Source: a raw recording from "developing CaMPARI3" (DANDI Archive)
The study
CaMPARI is a fluorescent calcium sensor that violet light converts permanently from green to red while calcium is high. It also dims reversibly when it binds calcium. To develop CaMPARI3, the authors expressed CaMPARI1 and candidate variants in mice with viral vectors and compared them by two-photon imaging of the living visual cortex.

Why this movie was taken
It is one of many recordings made for that comparison, here of CaMPARI1 (local AAV injection, mouse C5, P60) in primary visual cortex, 140 µm deep by the recording's name, excited at 950 nm. Whether stimuli were shown, or whether photoconversion came before, is not stated. Left: fluorescence; active neurons should darken. Right: the same area, with the fall below each pixel's 85th percentile in noise units, so dimming is white. Faint flickering mottle is noise; movement, bleaching, stray light or vessel shadows can also show. The clip runs 0 to 39.73 s in 150 frames, each averaging 8 raw frames (30 Hz, about 0.27 s), smoothed in time and space, with fixed contrast. It is an excerpt (raw frames 6483-7682 of 9640) of the central field, chosen using the authors' traces, so not a random sample. No motion or bleaching correction was applied. Scale not recorded.

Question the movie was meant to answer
Does CaMPARI1 fluorescence change over time in this field, and if so where, when and for how long?

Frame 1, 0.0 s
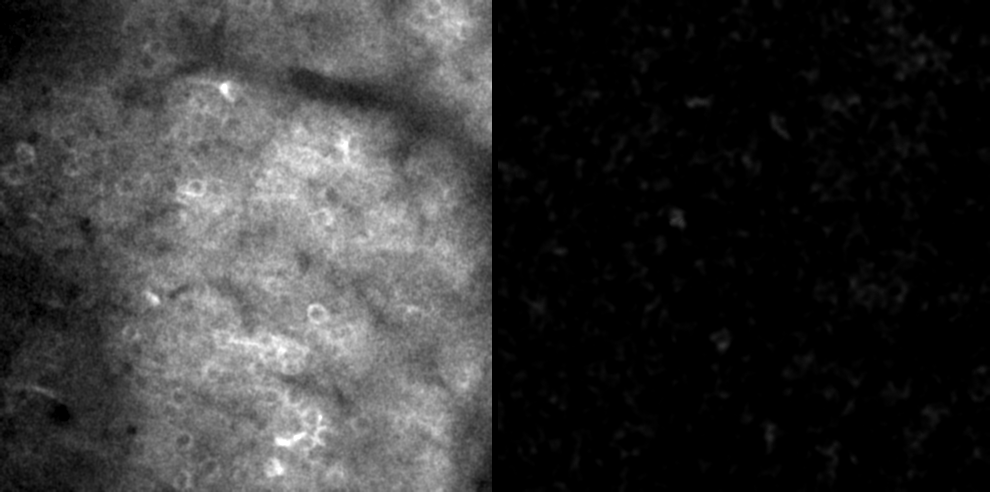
These are probably upper layer 2/3 neurons of a living mouse's primary visual cortex, about 140 µm deep, made to express CaMPARI1 by a local virus. Many cell bodies appear as rings around dark centres, because the sensor fills the cytoplasm and is largely kept out of the nucleus. Between them, fine dendrites and axons merge into a glowing neuropil. The dark band crossing the tissue is probably a blood vessel, which holds no sensor and absorbs light, and uneven infection or shading could explain the dimmer flank. A few very bright, branched profiles may be strongly expressing cells or processes.

When a neuron fires, calcium enters through voltage-gated channels, binds the sensor's calmodulin and reversibly dims it; pumps and exchangers then clear the calcium and brightness returns. Violet light would make a lasting record of high calcium, but nothing here shows that being applied. The test is whether cells dim and recover during ongoing activity.

For now the field is mostly near its own bright level, which suggests low calcium but gives no absolute value. The dimming map holds only faint mottle and a few weak, compact patches, some about cell-body sized, which could be slight calcium elevation or noise.

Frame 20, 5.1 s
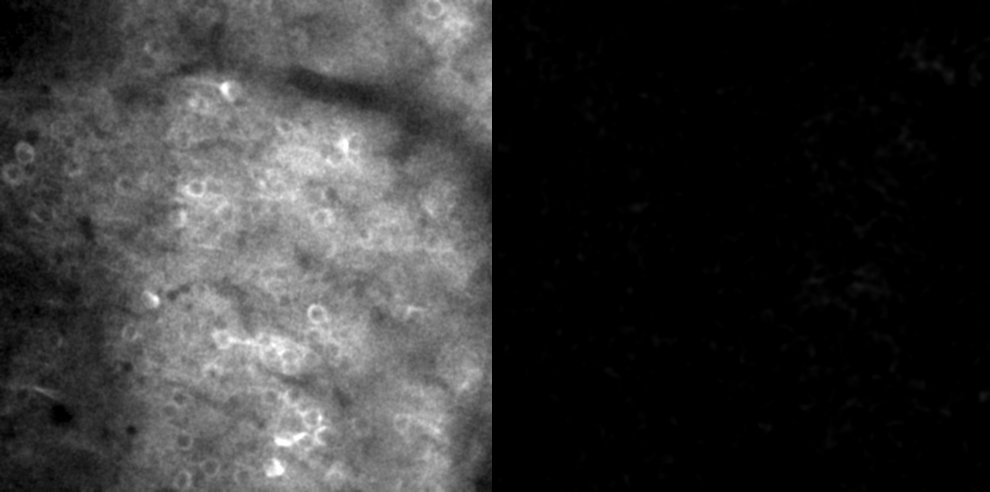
Several neurons are probably returning to low calcium over the first seconds. The weak, compact patches of dimming do not fade in step: the one at the bright chain is gone by about 1.6 s, while those at the half-ring cell left of the centre and just below the vessel persist to about 3 s and clear by 4.3 s. The half-ring's own fluorescence is about 8% low until then and recovers within a second, so these patches were real cells rather than noise. Pumps and exchangers clearing calcium, with CaMPARI1 then releasing it, would produce such a brightening; the rises themselves would have come before the clip began.

Near 2.7 s a faint, field-wide mottle rises and subsides as the whole field dips by about 2%. A small change in illumination or blood absorption, or weak neuropil calcium, could do this. The tissue keeps its place and sharpness. By 5.1 s nearly all of it is close to its own bright level, and no new cell has dimmed.

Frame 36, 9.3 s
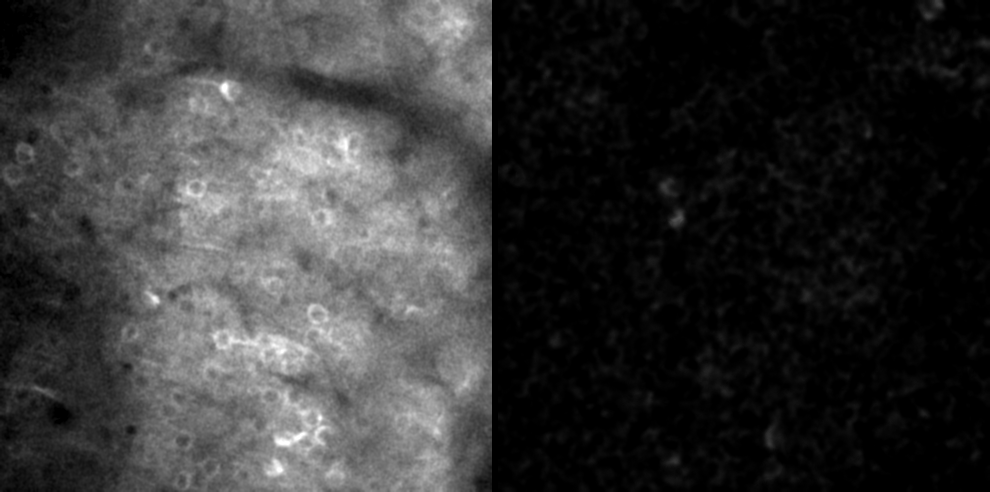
Several neurons begin to take up calcium, judging by a local loss of CaMPARI1 fluorescence. Until about 8.0 s the tissue stays near its own bright level. Then, from about 8.5 s, the half-ring cell body left of the centre darkens, losing roughly half of its eventual fall by 9.3 s; the bright profile beside its ring-shaped neighbour and a ring beyond the vessel weaken with it. All three sites light up in the dimming map, with a fine mottle across the field.

Movement is the main alternative, because a cell leaving the imaged plane would also vanish. Yet the tissue shifts sideways by only about 1% of a cell body's width, and ring-shaped cells elsewhere keep their contrast. A thin process below the half-ring becomes slightly clearer, so a very small displacement is possible, but it should not erase a whole cell body while leaving its neighbours sharp. Firing that opens voltage-gated calcium channels in a few cells together is the better explanation. The mottle may be weak neuropil calcium, or light lost to blood.

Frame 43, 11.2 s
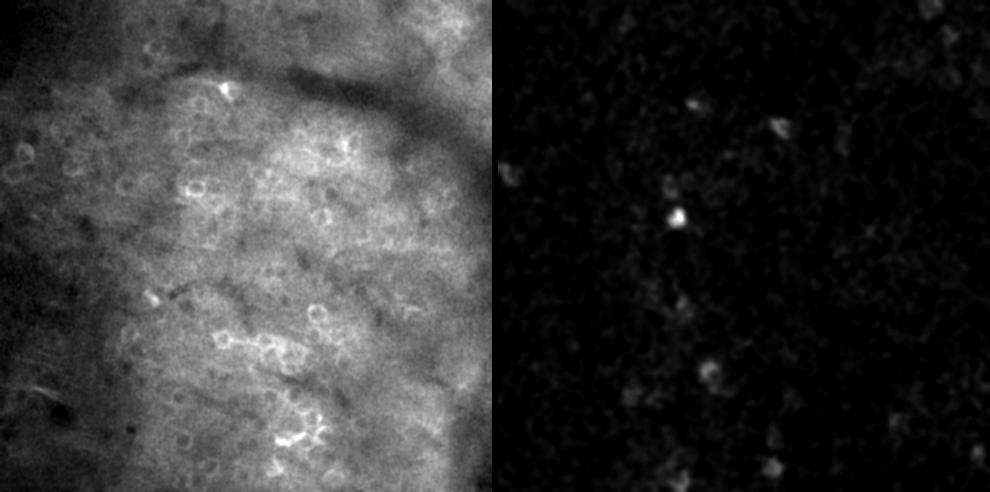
More neurons join, and the half-ring cell's calcium probably keeps rising: its fluorescence falls steadily to about 29% below its earlier level by 11.2 s. From about 9.6 s, separate cell-sized sites dim gradually below the bright chain, beneath the vessel, in the dimmer flank and near the lower edge, while the ring beyond the vessel, among the first to respond, levels off by 10.7 s and begins to ease. The profile beside the half-ring's neighbour stays moderately dim.

These are scattered single cell bodies amid neighbours that stay bright and sharp, which fits different neurons being driven at different strengths and delays. A drift of the tissue would make other cells appear as these disappear, but no comparable set of brightening cells is seen. CaMPARI1 would follow calcium with a lag and sum successive bursts, so a smooth decline over two or three seconds may hide many separate spikes. The neuropil also dims by a few percent, which could be activity in fine processes or light absorbed by blood.

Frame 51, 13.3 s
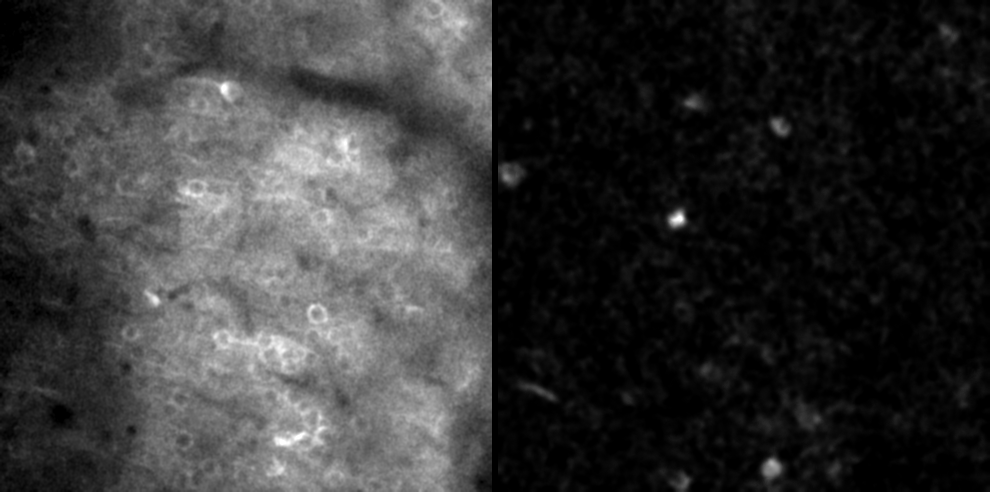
Individual neurons are now on different schedules, as expected if each fires and clears calcium separately. The half-ring cell reaches its lowest level near 12.3 s, about 30% below rest, and has only just begun to brighten. The cell below the bright chain dims as a ring, then recovers mostly after 12.5 s. The lower-edge cell deepens until about 12.3 s and stays dim, while one in the dimmer flank is still darkening. Ring-shaped dimming is expected when cytoplasmic CaMPARI1 binds calcium around a nucleus that holds little sensor.

Two sites start late. From about 12.5 s a thin process in the dimmer flank, probably a dendrite or axon, darkens along its length, and by 13.3 s a cell-sized patch appears beside the bright branched profiles. Local calcium entry could explain both, although a thin process is also the structure most easily lost by a slight displacement. The rest of the field keeps its place, so movement is a weak explanation for cells that go opposite ways in the same second.

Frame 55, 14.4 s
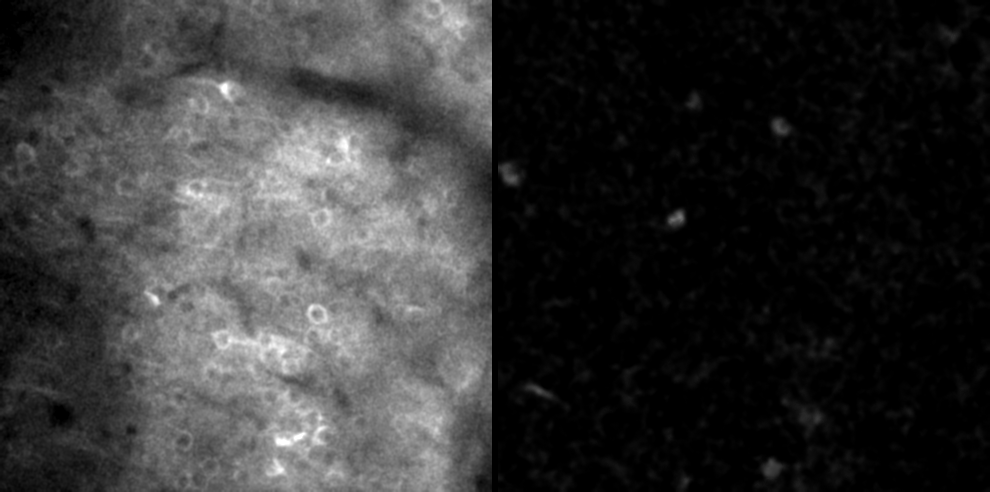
Calcium is probably falling in several neurons together. The half-ring cell, strongly dimmed since about 9 s, regains about a third of its lost fluorescence, mostly after 13.6 s, and the lower-edge cell and the cells beneath the vessel weaken in the map over the same second. The cell in the dimmer flank, which kept darkening until about 13.9 s, now starts to recover too. The thin process in that flank is at its darkest near 13.9 s, about 13% below its bright level, and then eases.

A common turn toward brightness in scattered cells suggests that a shared drive has ended, after which pumps and exchangers lower calcium and CaMPARI1 releases it. The whole field brightens by only about a percent and the tissue does not visibly shift, so a shared optical change is far too small to account for recoveries of this size. The patch beside the bright branched profiles also fades, without yet clearing.

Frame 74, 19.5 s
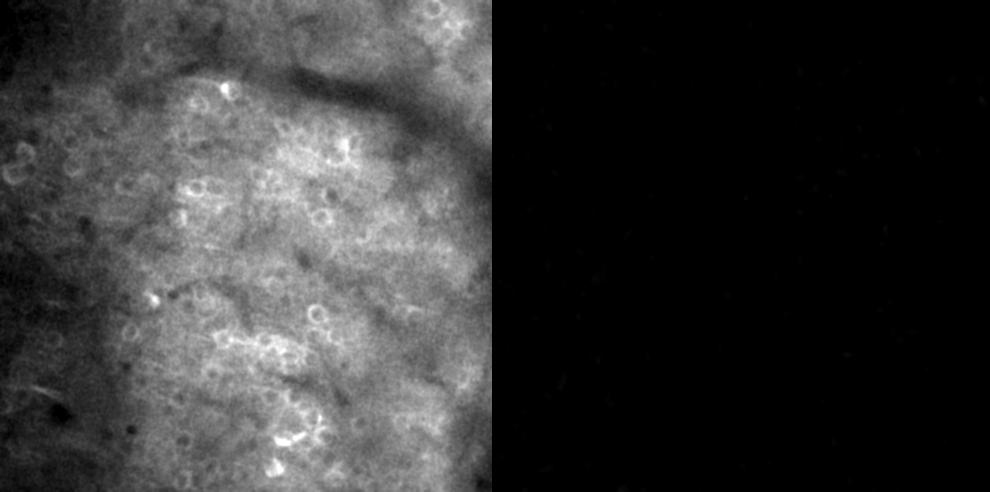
The dimmed neurons all return to their own bright levels, probably because their calcium is cleared and CaMPARI1 gives it up slowly. The cells beneath the vessel and in the dimmer flank, and the thin process there, have largely recovered by 16.0 s. The half-ring cell reaches half of its recovery near 15.5 s and goes on brightening to about 19.7 s, some 7 s after its lowest point. The lower-edge cell lingers, with a small rebound near 17.1 s that could be a little more firing, until it clears by 19.5 s.

Slow calcium unbinding is a known property of CaMPARI1, which a later version was built to speed up [PMC6202339], so the sensor may stay dim after a cell's own calcium has fallen. Differences between cells would then reflect how high calcium went and how long firing lasted. By 19.5 s even the fine mottle is nearly gone and the neuropil is about 3% brighter than during the dimming, as if the whole network were back at rest.

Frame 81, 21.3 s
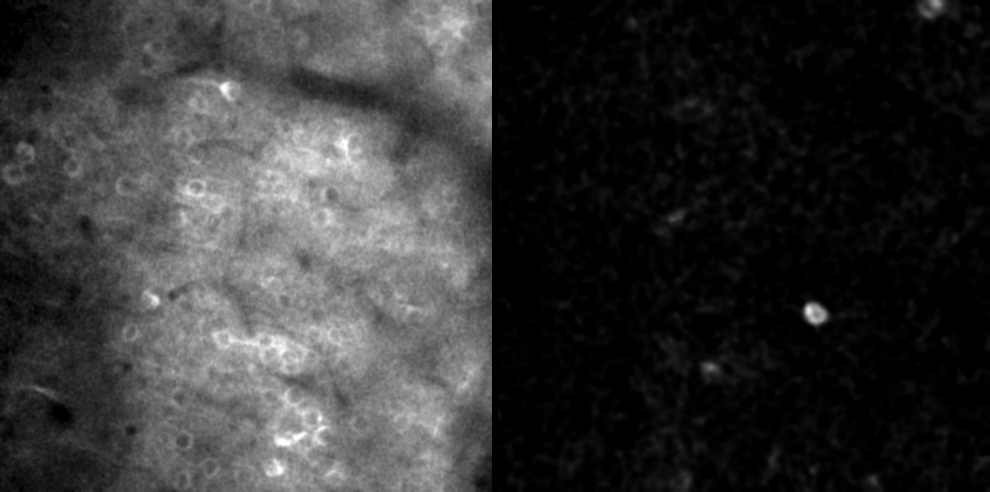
One neuron, the bright ring beside the chain of cells, very probably takes up calcium strongly. It holds its brightness to about 20.3 s, has lost half of its eventual fall by 21.1 s, and by 21.3 s is already darker than the neuropil around it. The loss follows its cytoplasm around a less affected nucleus, as expected if a burst of firing loads CaMPARI1 with calcium. Two smaller rings just below it stay sharp, so the plane has not left this patch of tissue; and a cell that merely slid out of focus should be replaced by ordinary neuropil, not by a dark disc.

The ring beyond the vessel dims at the same time, the cell below the chain nearly as fast, and the half-ring cell more weakly, with traces near the lower edge. This is about 12 s after the half-ring's first loss began, and several of the same cells take part, which hints at a drive that comes round again, such as a repeated visual stimulus.

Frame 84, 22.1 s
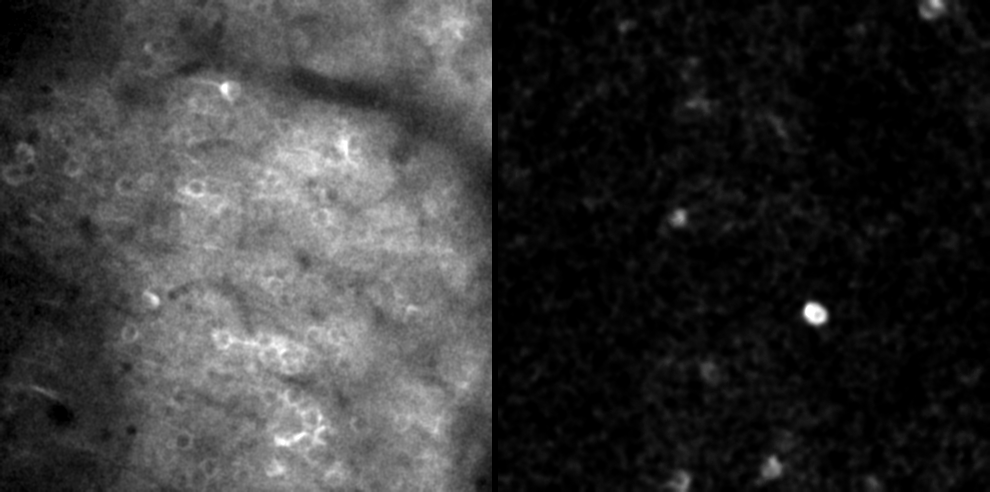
The bright ring's neuron now holds high calcium. Its fluorescence falls until about 21.9 s and then levels off roughly 31% below rest, and because the fluorescence itself stops falling, the plateau is not just the map reaching its upper limit. Continued firing could balance removal by pumps and exchangers, or calcium could have bound nearly all of the CaMPARI1. The cytoplasmic ring loses most; the centre dims less, and part of that may be out-of-focus cytoplasm above and below the nucleus.

Other neurons differ in direction, which argues against one shared cause such as movement. The half-ring cell dims progressively, while the site below the chain is already weakening. The bright cell body near the lower edge fades, as does a ring farther along that edge. The ring beyond the vessel darkens to about 21.9 s and then eases slightly. Faint mottle strengthens as the neuropil dims by a few percent; this may be weak activity in fine processes or light lost to blood.

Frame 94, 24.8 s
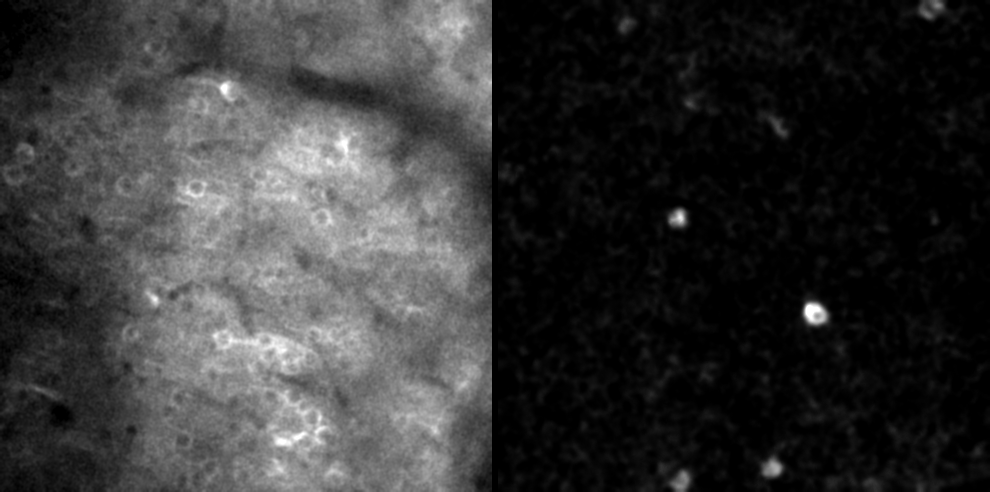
The bright ring's neuron stays strongly dimmed for the third second running, about 31% below rest, until about 24.5 s, so calcium is probably being held high by continued firing while the sensor sits near its floor. Where the ring was, there is a disc darker than the surrounding neuropil, with no other cell or process in its place, and the two rings below it remain clear. That is what a calcium-loaded cell should look like in this sensor, and not what a change of depth should leave.

The half-ring cell dims further until about 22.9 s, then holds, its second such episode. The two lower-edge cells deepen to about 23.5 s, and a short process below the vessel is darkest near 24 s. The ring beyond the vessel, by contrast, has been brightening slowly since 21.9 s. Sustained, weak and transient responses thus run side by side, as expected of neurons that share an input but respond to it differently.

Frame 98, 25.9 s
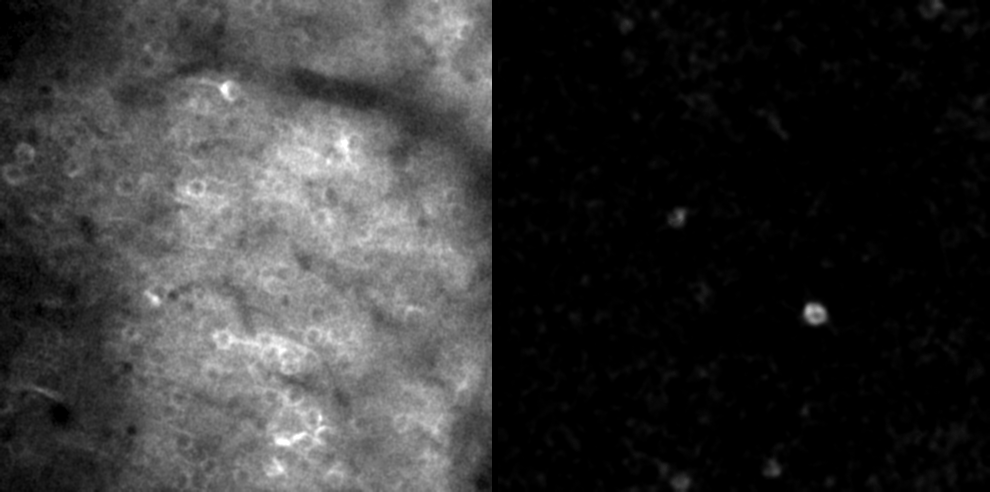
Several neurons start to recover together, as expected if a shared drive has ended and their calcium is falling. The bright ring's neuron begins to brighten near 24.8 s and has regained about a third of its loss by 25.9 s, leaving a clear ring of dimmed cytoplasm around its nucleus. The half-ring cell recovers about as much over the same second, and both lower-edge cells, the ring beyond the vessel and the short process fade in the map too. In both episodes the common turn comes roughly 4 to 5 s after the first cells began to dim.

Pumps and exchangers would be lowering calcium, with CaMPARI1 releasing it gradually. The field as a whole brightens by only about 2%, far less than the recovery in these cells, so a shared optical change cannot be the main cause, though it may add a little. Cells this widely scattered need not be wired together: a common sensory input, or a change in the animal's state, could start and stop them at the same time.

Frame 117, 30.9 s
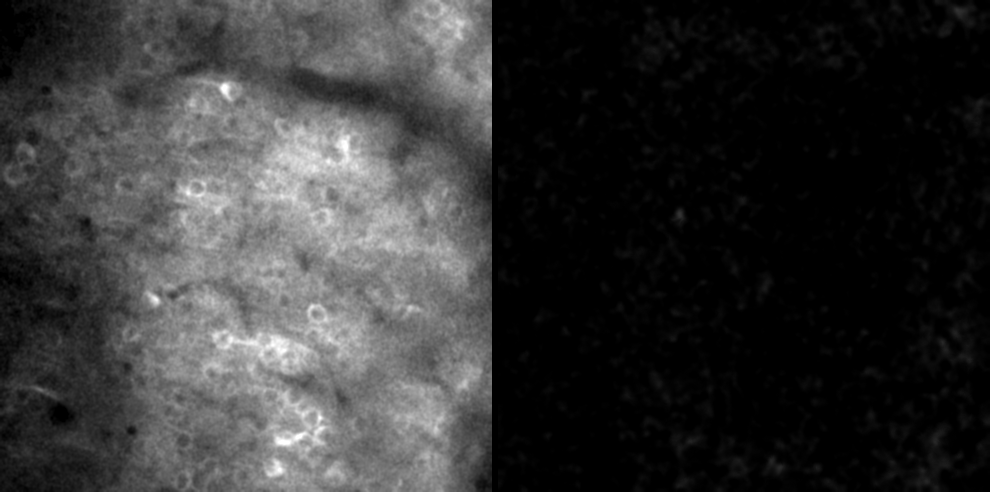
The bright ring's neuron completes its recovery as its cytoplasmic calcium returns to a low level. Half of its lost fluorescence is back by 26.4 s, yet it is still about 9% dim at 28.3 s and close to rest only by about 30.7 s; the map, which hides small falls, makes it seem finished by 29.3 s. The onset took about 1 s, which is near the limit of the averaging, whereas recovery took about 6 s. Quick influx during firing, then slower removal by pumps and exchangers and slow release from CaMPARI1, would give this asymmetry.

Other cells follow their own courses. The half-ring cell pauses, even dims slightly again near 28 s, then drifts to a trace without fully regaining its earlier brightness. One lower-edge cell strengthens to about 28.3 s and fades by 30 s, and a small neighbouring site dims briefly with it, as a little late firing might do. One long calcium episode in the bright ring, about 4 s of strong dimming and a slow tail, is now well supported.

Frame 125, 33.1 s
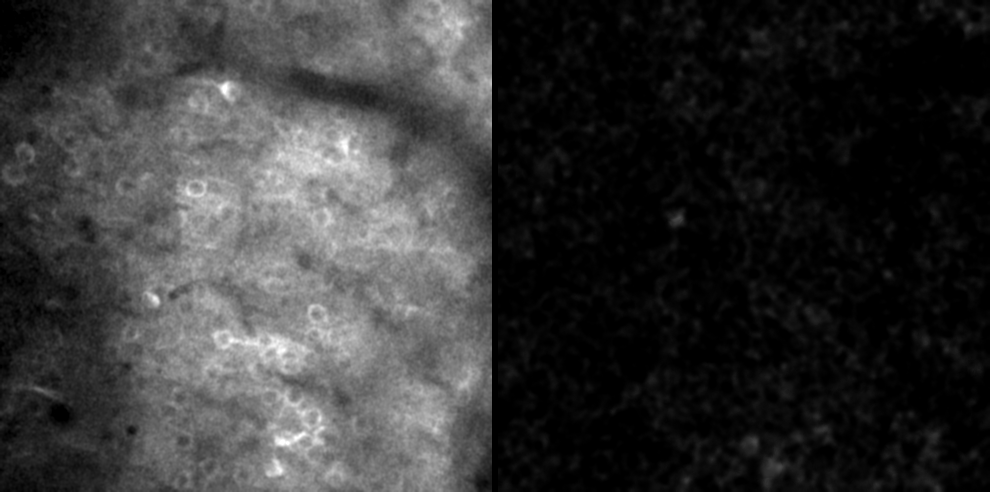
Most neurons are at low calcium when this interval opens, and a new, weak round of dimming begins as it closes. The bright ring's neuron is clearly visible and reaches its recovered level near 31.5 s. From about 32.3 s it slips again, to about 8% below rest by 33.1 s, with a faint patch over it that barely exceeds the mottle. The half-ring cell's trace is weakest near 31.5 s and strengthens after 32.5 s, and two sites near the lower edge, one at the bright cell body, emerge by 32.8 s.

This comes about 12 s after the second round and 24 s after the first, in several of the same cells. A repeated input that lets a little calcium into each would explain both the timing and the membership. Faint mottle spreads through the neuropil as the field loses about a percent, which could be weak activity there or a small loss of light, but the cell bodies lose more than their surroundings.

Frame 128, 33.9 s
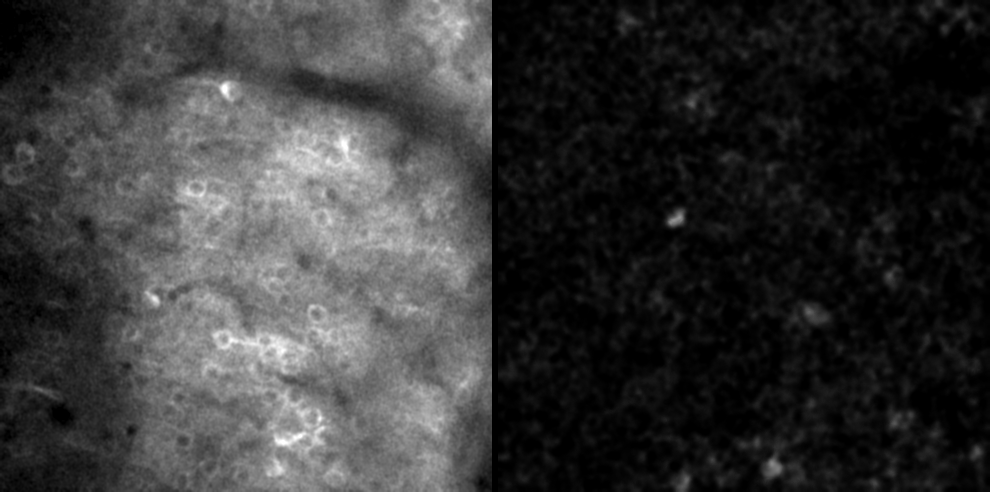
Several neurons are losing brightness together, most likely because calcium is entering them again. The half-ring cell dims steadily, its third such episode, passing half of its fall near 33.9 s; the half-way points of its three falls, at 9.3, 21.6 and 33.9 s, are evenly spaced by about 12.3 s. The bright ring's neuron dims as well, levelling off by 33.6 to 33.9 s about 13% below rest. Its ring is still easy to see, unlike at 21.3 s, so it probably admits far less calcium this time.

The bright cell body and another site at the lower edge strengthen too, as do cells just below and beyond the vessel. Their sizes differ from the last round, as expected if each cell responds more to some repeats than to others. The mottle also rises as the neuropil dims by a few percent, but the tissue stays in place to about 1% of a cell body's width, so displacement is unlikely to be the main cause.

